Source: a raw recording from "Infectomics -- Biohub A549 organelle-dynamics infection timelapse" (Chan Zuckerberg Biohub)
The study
Live A549 human lung adenocarcinoma cells carrying fluorescent reporters are filmed in 3D over time on Mantis, a combined label-free and light-sheet fluorescence microscope, to follow organelles with and without virus. With this marker pair, four fields come from an uninfected well (B1) and four from a well given dengue virus at MOI 5 (B2).

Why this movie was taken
It is one field of the uninfected control well, with no virus or vehicle added; it was not chosen for any event and may be uneventful. Top panel: fluorescence, green = H2B (nucleus), magenta = CAAX (plasma membrane). Bottom panel: label-free phase of the same field, one plane. No channel reports infection. 125 frames, 10 min apart, from 3 h to 23.67 h after the plate's other wells were infected (taking the archive's hours post perturbation as the first frame). 0.191 µm per pixel. The fluorescence is a projection that may not span the cells' whole depth, shown with gamma 0.7 and fixed contrast; the brightest parts can saturate. Bleaching, drift and focus are uncorrected. Fields of one well may overlap, so they are not independent replicates.

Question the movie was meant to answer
How do the nuclei, plasma membrane, shape and behaviour of uninfected A549 cells look over about 21 h of imaging, as a baseline for the dengue-infected well?

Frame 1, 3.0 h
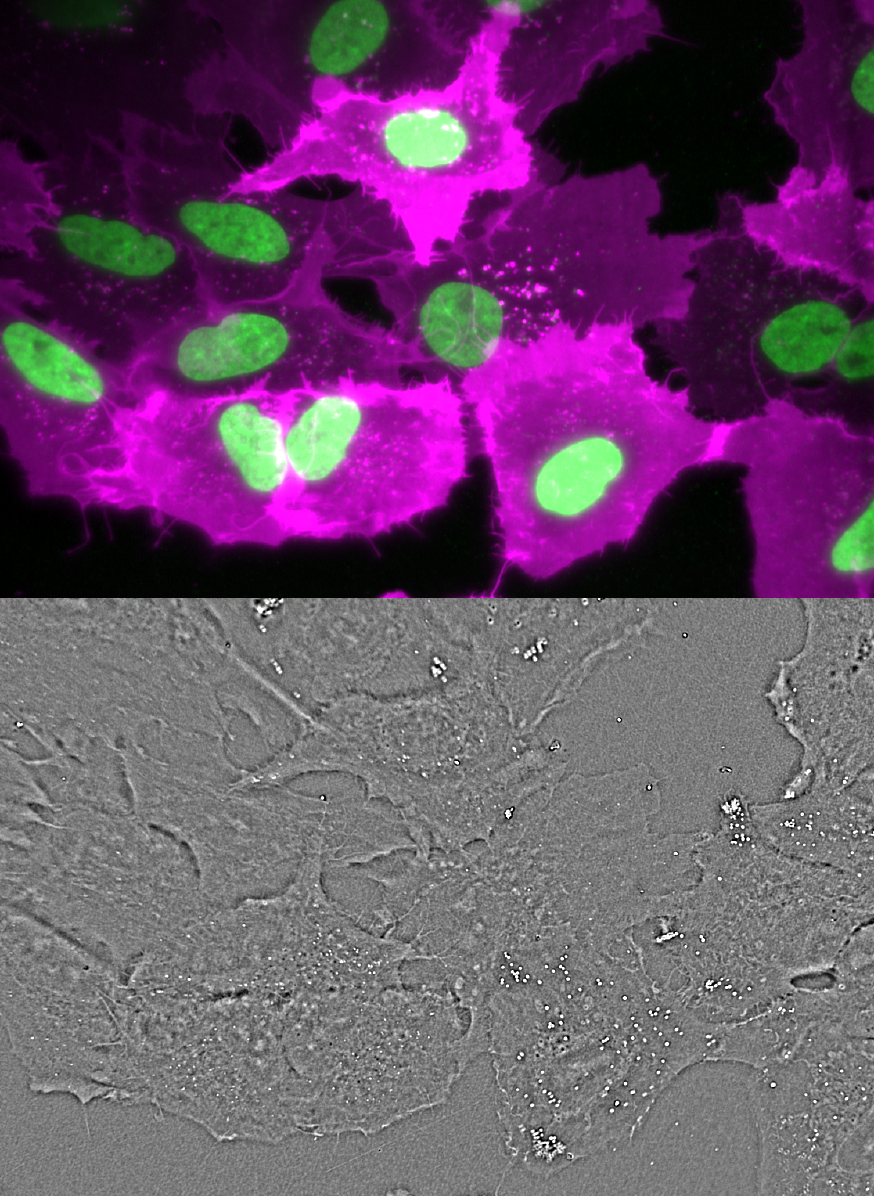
These A549 cells are alveolar-type carcinoma cells that spread on a substrate, crawl, divide and form loose epithelial contacts. H2B joins nucleosomes and so reports chromatin. The CAAX tag is lipid-modified and anchors its reporter to the inner face of the plasma membrane, and some reaches internal membranes through endocytic and secretory traffic. With no virus added, the movie asks how much division, movement and membrane remodelling these cells show on their own, the baseline for judging dengue effects.

At 3 h the cells form a well-spread, incomplete sheet with bare substrate still open to migration. All clearly visible nuclei are in interphase, smooth and oval or slightly indented, with no condensed chromosomes. Broad, thin lamellae and fine filopodia or retraction fibres line the free edges, while a strongly labelled, angular cell reaches across its neighbours. Two closely paired nuclei with intense CAAX signal between them may belong to recent daughters, though two abutting cells would look similar. One dim, flat cell holds a cluster of CAAX-rich puncta beside its nucleus, probably endosomes or lysosomes. Phase also shows refractile granules, possibly lipid droplets or lamellar bodies. Reporter brightness differs greatly between cells, most likely reflecting expression level rather than physiological state.

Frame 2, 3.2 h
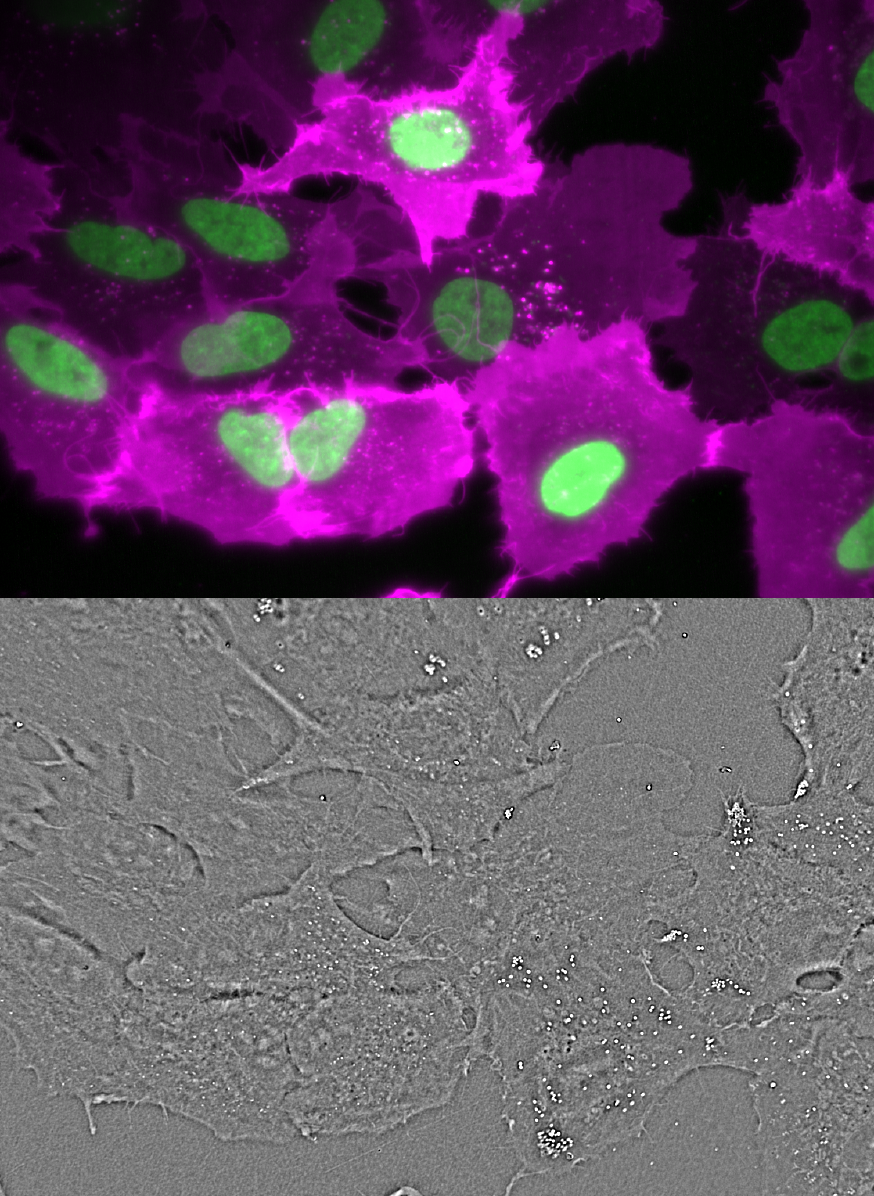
The dim, flat cell with the CAAX-rich puncta is pushing its lamella into the bare substrate. Its angular front has become a smooth, broad fan, seen in both CAAX and phase, and part of the edge has advanced by several micrometres in 10 min. This probably reflects Arp2/3-driven actin assembly behind a Rac-active membrane. The edge also indents beside the fan, so the cell is redistributing protrusion rather than expanding everywhere.

On the opposite side of its nucleus, the gap between this cell and its neighbours has opened and changed shape, with thin membrane strands still crossing it. These are probably retraction fibres or stretched contacts, consistent with front protrusion coupled to rear pulling. Its nucleus has already moved about 2 µm toward the lamella, less than the front has advanced. The puncta stay clustered on the lamella side, as expected of a perinuclear endosomal pool. The strongly labelled angular cell has narrowed its downward process.

All visible nuclei remain in interphase, and membrane still separates the paired nuclei, so their origin stays undecided.

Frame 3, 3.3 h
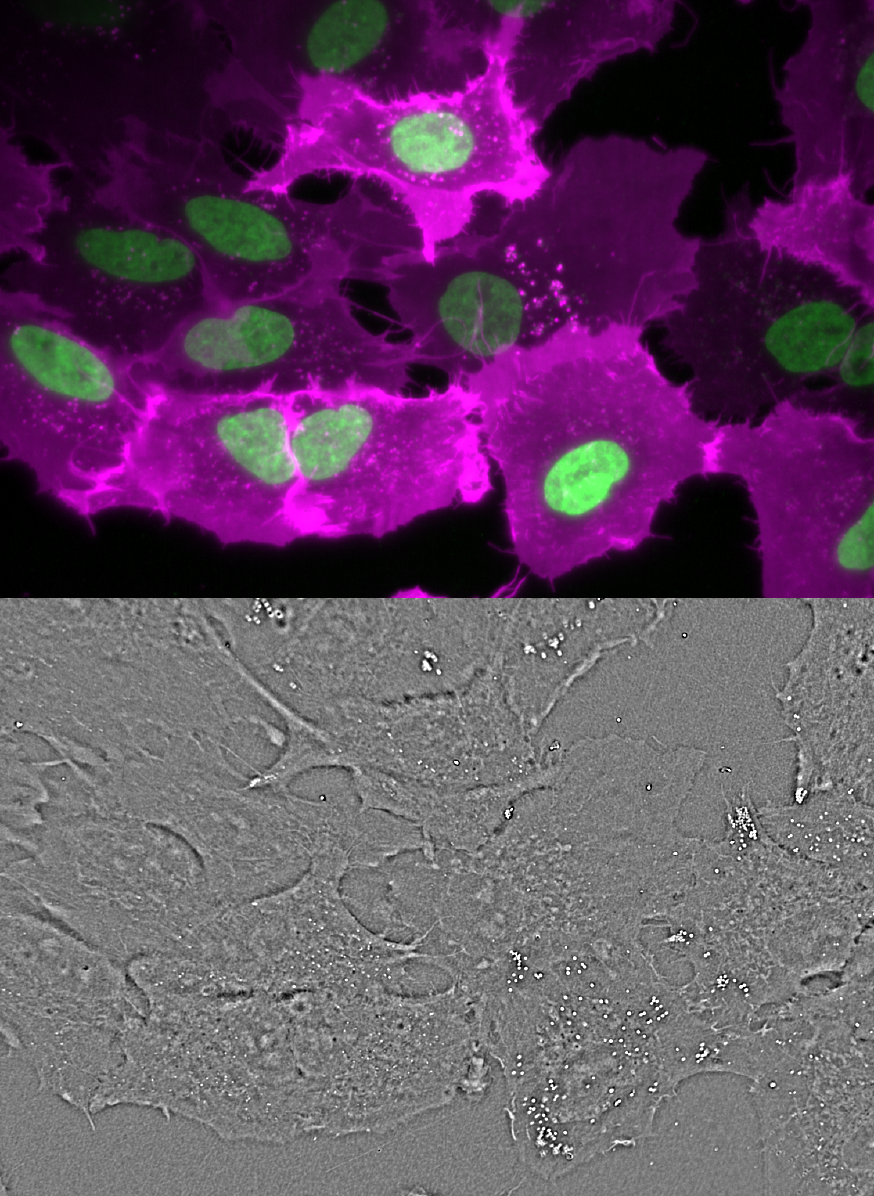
The dim cell is still extending into bare substrate, but its lamella is now advancing mainly at one corner. The smooth fan has become angular, and the notch beside it has partly filled, consistent with protrusion switching between neighbouring stretches of edge. Its CAAX-rich puncta are drawn into tighter clumps, perhaps endosomes gathering or fusing along microtubules, though a change in the sampled depth could also group them.

Below it, the cell with the strongest H2B signal has pulled in its tapered tail and spread a rounder lower margin, so adhesions at the tip have probably released. Across the gap, the right-hand cell of the pair has built a thick, folded, CAAX-rich edge that also stands out in phase. This is probably a membrane ruffle, where actin lifts membrane that has not adhered; a cluster of blebs is less likely.

All clearly visible nuclei remain in interphase. Nucleoli now show as dark patches in the brightest nucleus because its signal saturates less, so this is not evidence of chromatin reorganisation.

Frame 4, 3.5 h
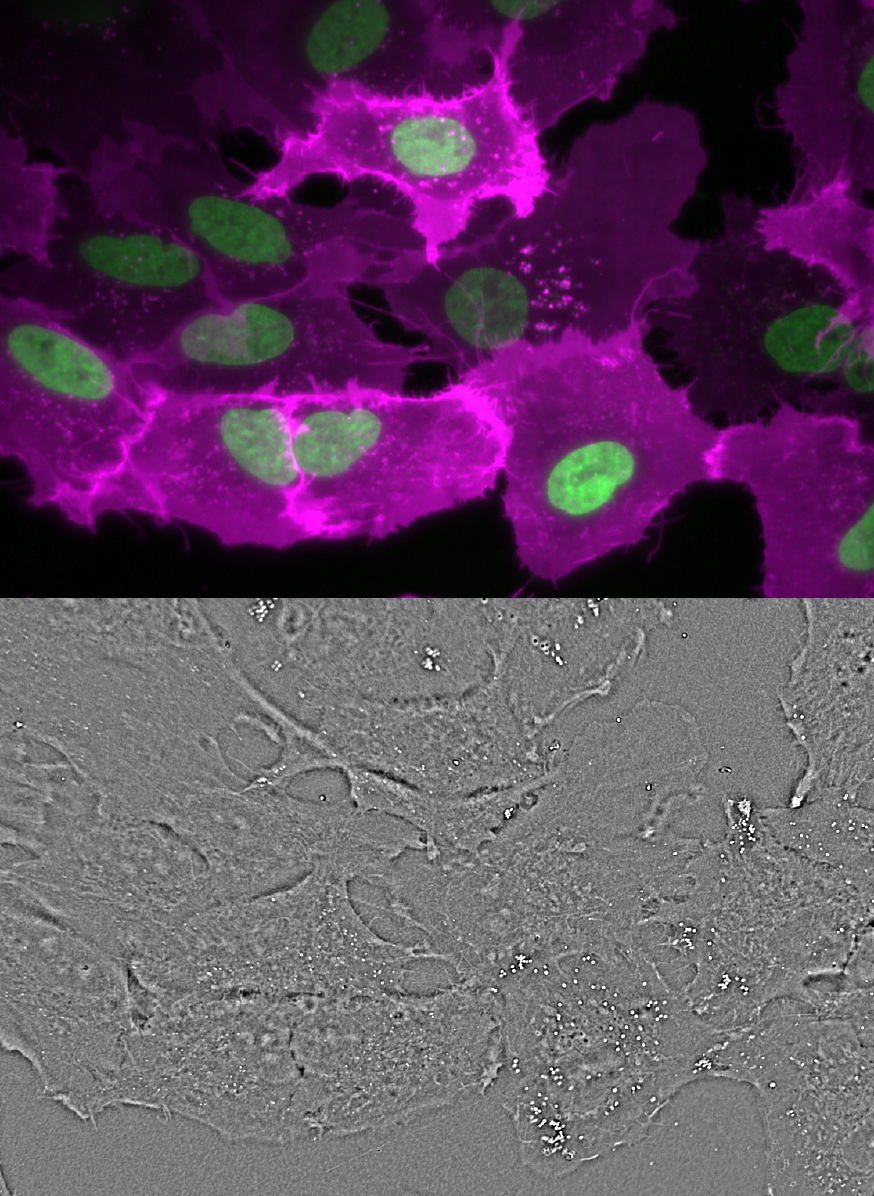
The dim cell has resumed broad protrusion: its angular corner has rounded into a lobe that has advanced roughly 8 µm farther into bare substrate, visible in both CAAX and phase. The side notch remains, so actin-driven growth is still concentrated on one stretch of edge. Its nucleus is following more slowly, by about 1.5 µm in this step and 5 µm since 3.0 h, and the CAAX-rich puncta remain beside it, so the lamella leads while the cell body trails.

The right-hand cell of the pair has unfolded its thick edge into a flatter margin and advanced about 3 µm, closing much of the cleft with the cell that has the strongest H2B signal. This strengthens the ruffle reading: lifted membrane has probably settled and attached, though blebs can also be reabsorbed. The two cells now meet along a longer front, but CAAX cannot show whether cadherin junctions have formed.

The clearly visible nuclei remain in interphase, so this is edge remodelling without visible division.

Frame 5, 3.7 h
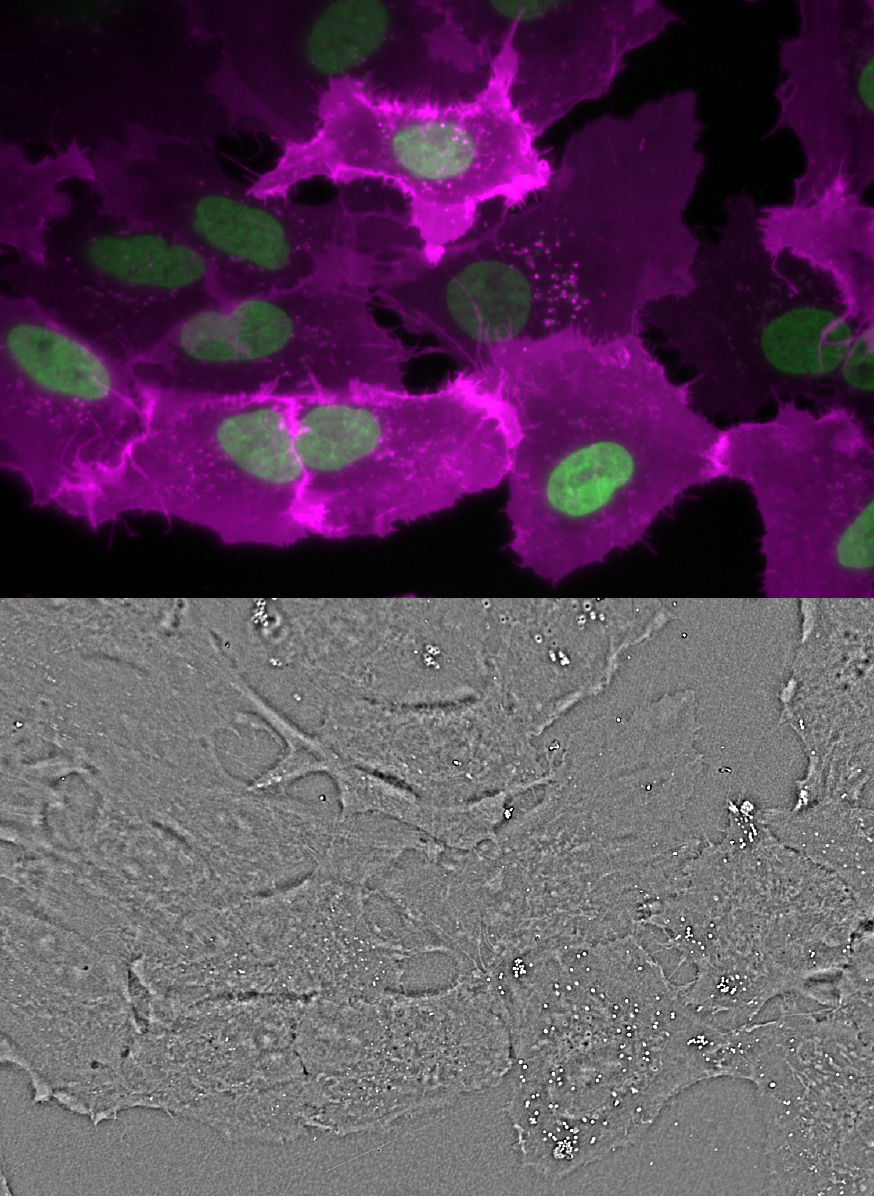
The A549 sheet is closing one of its internal gaps while the dim cell remodels its leading edge. The cell left of the gap has pushed its lamella toward the dim cell, and the upper opening has shrunk to small holes bridged by membrane; phase also loses its outline there, while the lower opening persists. Opposing lamellae are probably spreading along the retained strands, though contact does not prove a sealed junction.

On its free side, the dim cell has filled much of its notch and extended a pointed upper corner, but the intervening lobe has pulled back slightly. Protrusion is thus still switching between stretches of edge, while the nucleus keeps moving forward by about 1.5 µm. Its CAAX-rich clumps have separated into discrete puncta, so the earlier grouping was probably reversible clustering or changed depth sampling rather than fusion.

In the pair, the right-hand nucleus has become rounder and less indented, perhaps through relaxed cytoskeletal pressure or slight rotation. Its chromatin remains uncondensed, so this is not evidence of mitotic entry.

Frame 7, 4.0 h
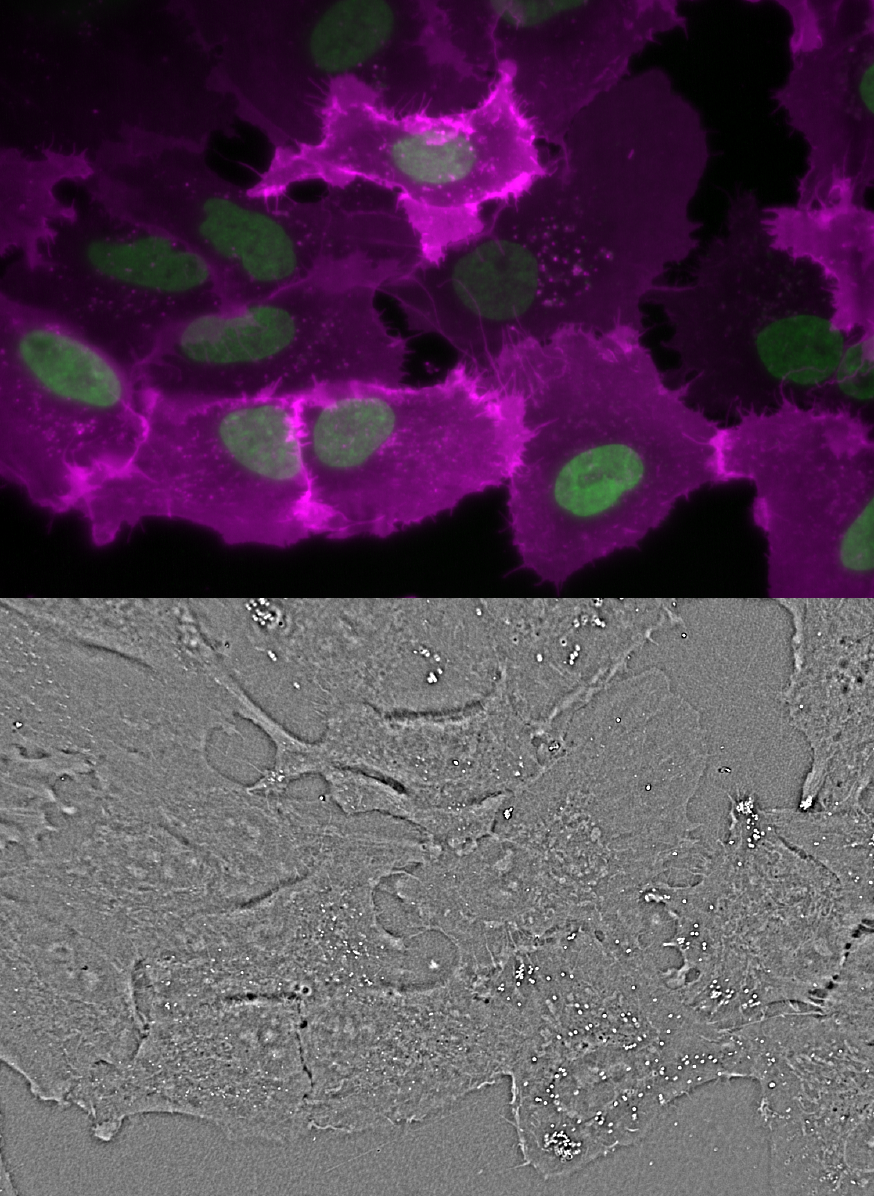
The dim cell has widened its front into a broad, smooth fan, replacing the pointed corner. The edge beside that corner has advanced by about 7 µm, mostly in the last 10 min, and phase shows the same thin margin. Actin-driven protrusion probably spread sideways from the corner. The round nucleus has moved about 4 µm the same way over these 20 min, so body translocation is running alongside protrusion, with the CAAX-rich puncta still on the lamella side.

Behind this cell, the gap that seemed to be closing has reopened: the upper holes widened and merged with the lower opening. The earlier approach was therefore transient, not a seal, and forward pull by the lamella or retraction of the neighbour's edge could have undone it. Long CAAX-labelled strands still cross there, probably retraction fibres or stretched contacts.

The strongly labelled cell has shortened its upper process while its lower one broadens from a wedge into a fan. In the pair, the nuclei have moved about 2–3 µm apart while the membrane border persists, so nuclei shift within coupled cells. Visible chromatin remains in interphase.

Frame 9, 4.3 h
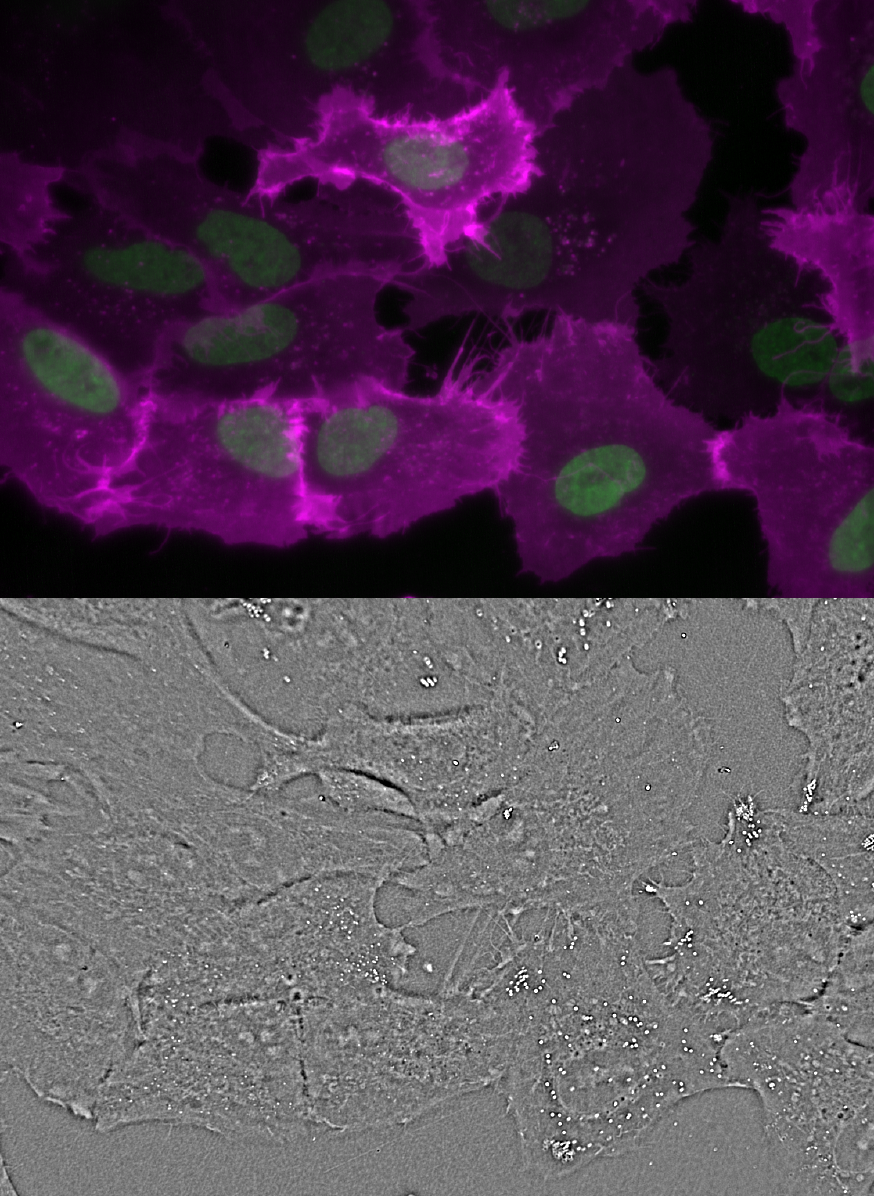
The dim cell is now bringing its body forward faster than its front. Its nucleus, which had advanced about 2 µm per 10-min step, moved about 6 µm in two steps while nearby nuclei stayed almost in place and the leading edge advanced little. Its rear margin withdrew steadily over both steps, and phase confirms the wider bare gap behind it. Actomyosin contraction and release of rear adhesions probably drive this. The left neighbour's edge barely moved, favouring rear retraction of the dim cell as the cause of the gap.

Straight CAAX-rich strands now fan across this gap. Their strong signal matches the right-hand cell of the pair better than the dim cell, so many are probably that cell's filopodia or stretched contacts, exposed or drawn out as the dim cell left.

The strongly labelled cell has reshaped its lower fan into a narrower, spiky process with a bright fold, probably a ruffle or partial retraction. Visible nuclei remain in interphase.

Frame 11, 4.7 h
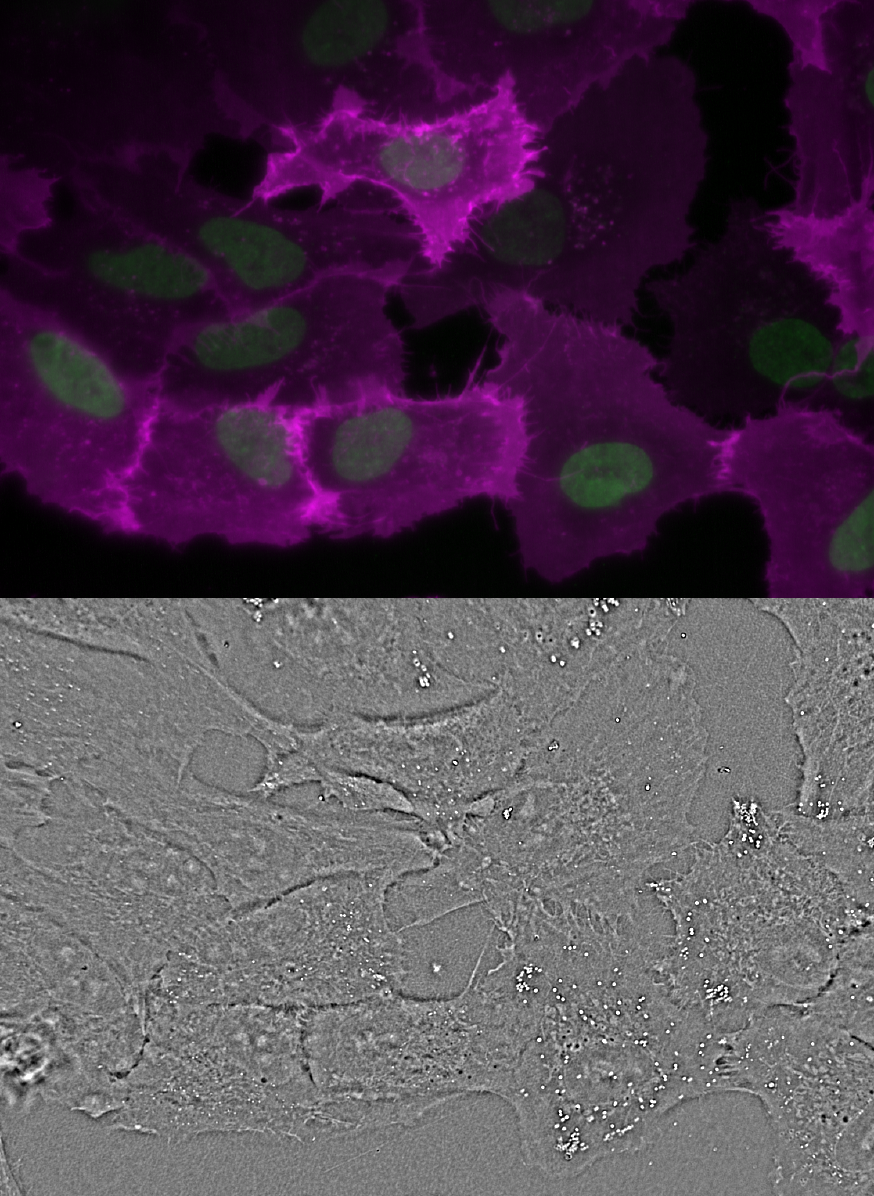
The cell with the strongest H2B signal is now spreading into the space the dim cell vacated. Its upper lamella advanced several micrometres into the gap, as CAAX and phase both show, while most of the strands that crossed there disappeared over the two steps; only a few remain. The lamella probably spread over some of them, and others retracted or broke. The gap has become compact rather than sealed.

The dim cell's nucleus has moved about 4 µm farther toward the front, well beyond the small shifts of most nearby nuclei, and now lies nearer its CAAX-rich puncta. The leading margin has stalled, with part of its side pulling back slightly. The cell body is therefore still catching up, probably through rear contraction and forward pull on the nucleus.

The strongly labelled cell has smoothed its folded lower process into a tapered wedge, fitting a transient ruffle or partial retraction. Clearly visible nuclei remain in interphase.

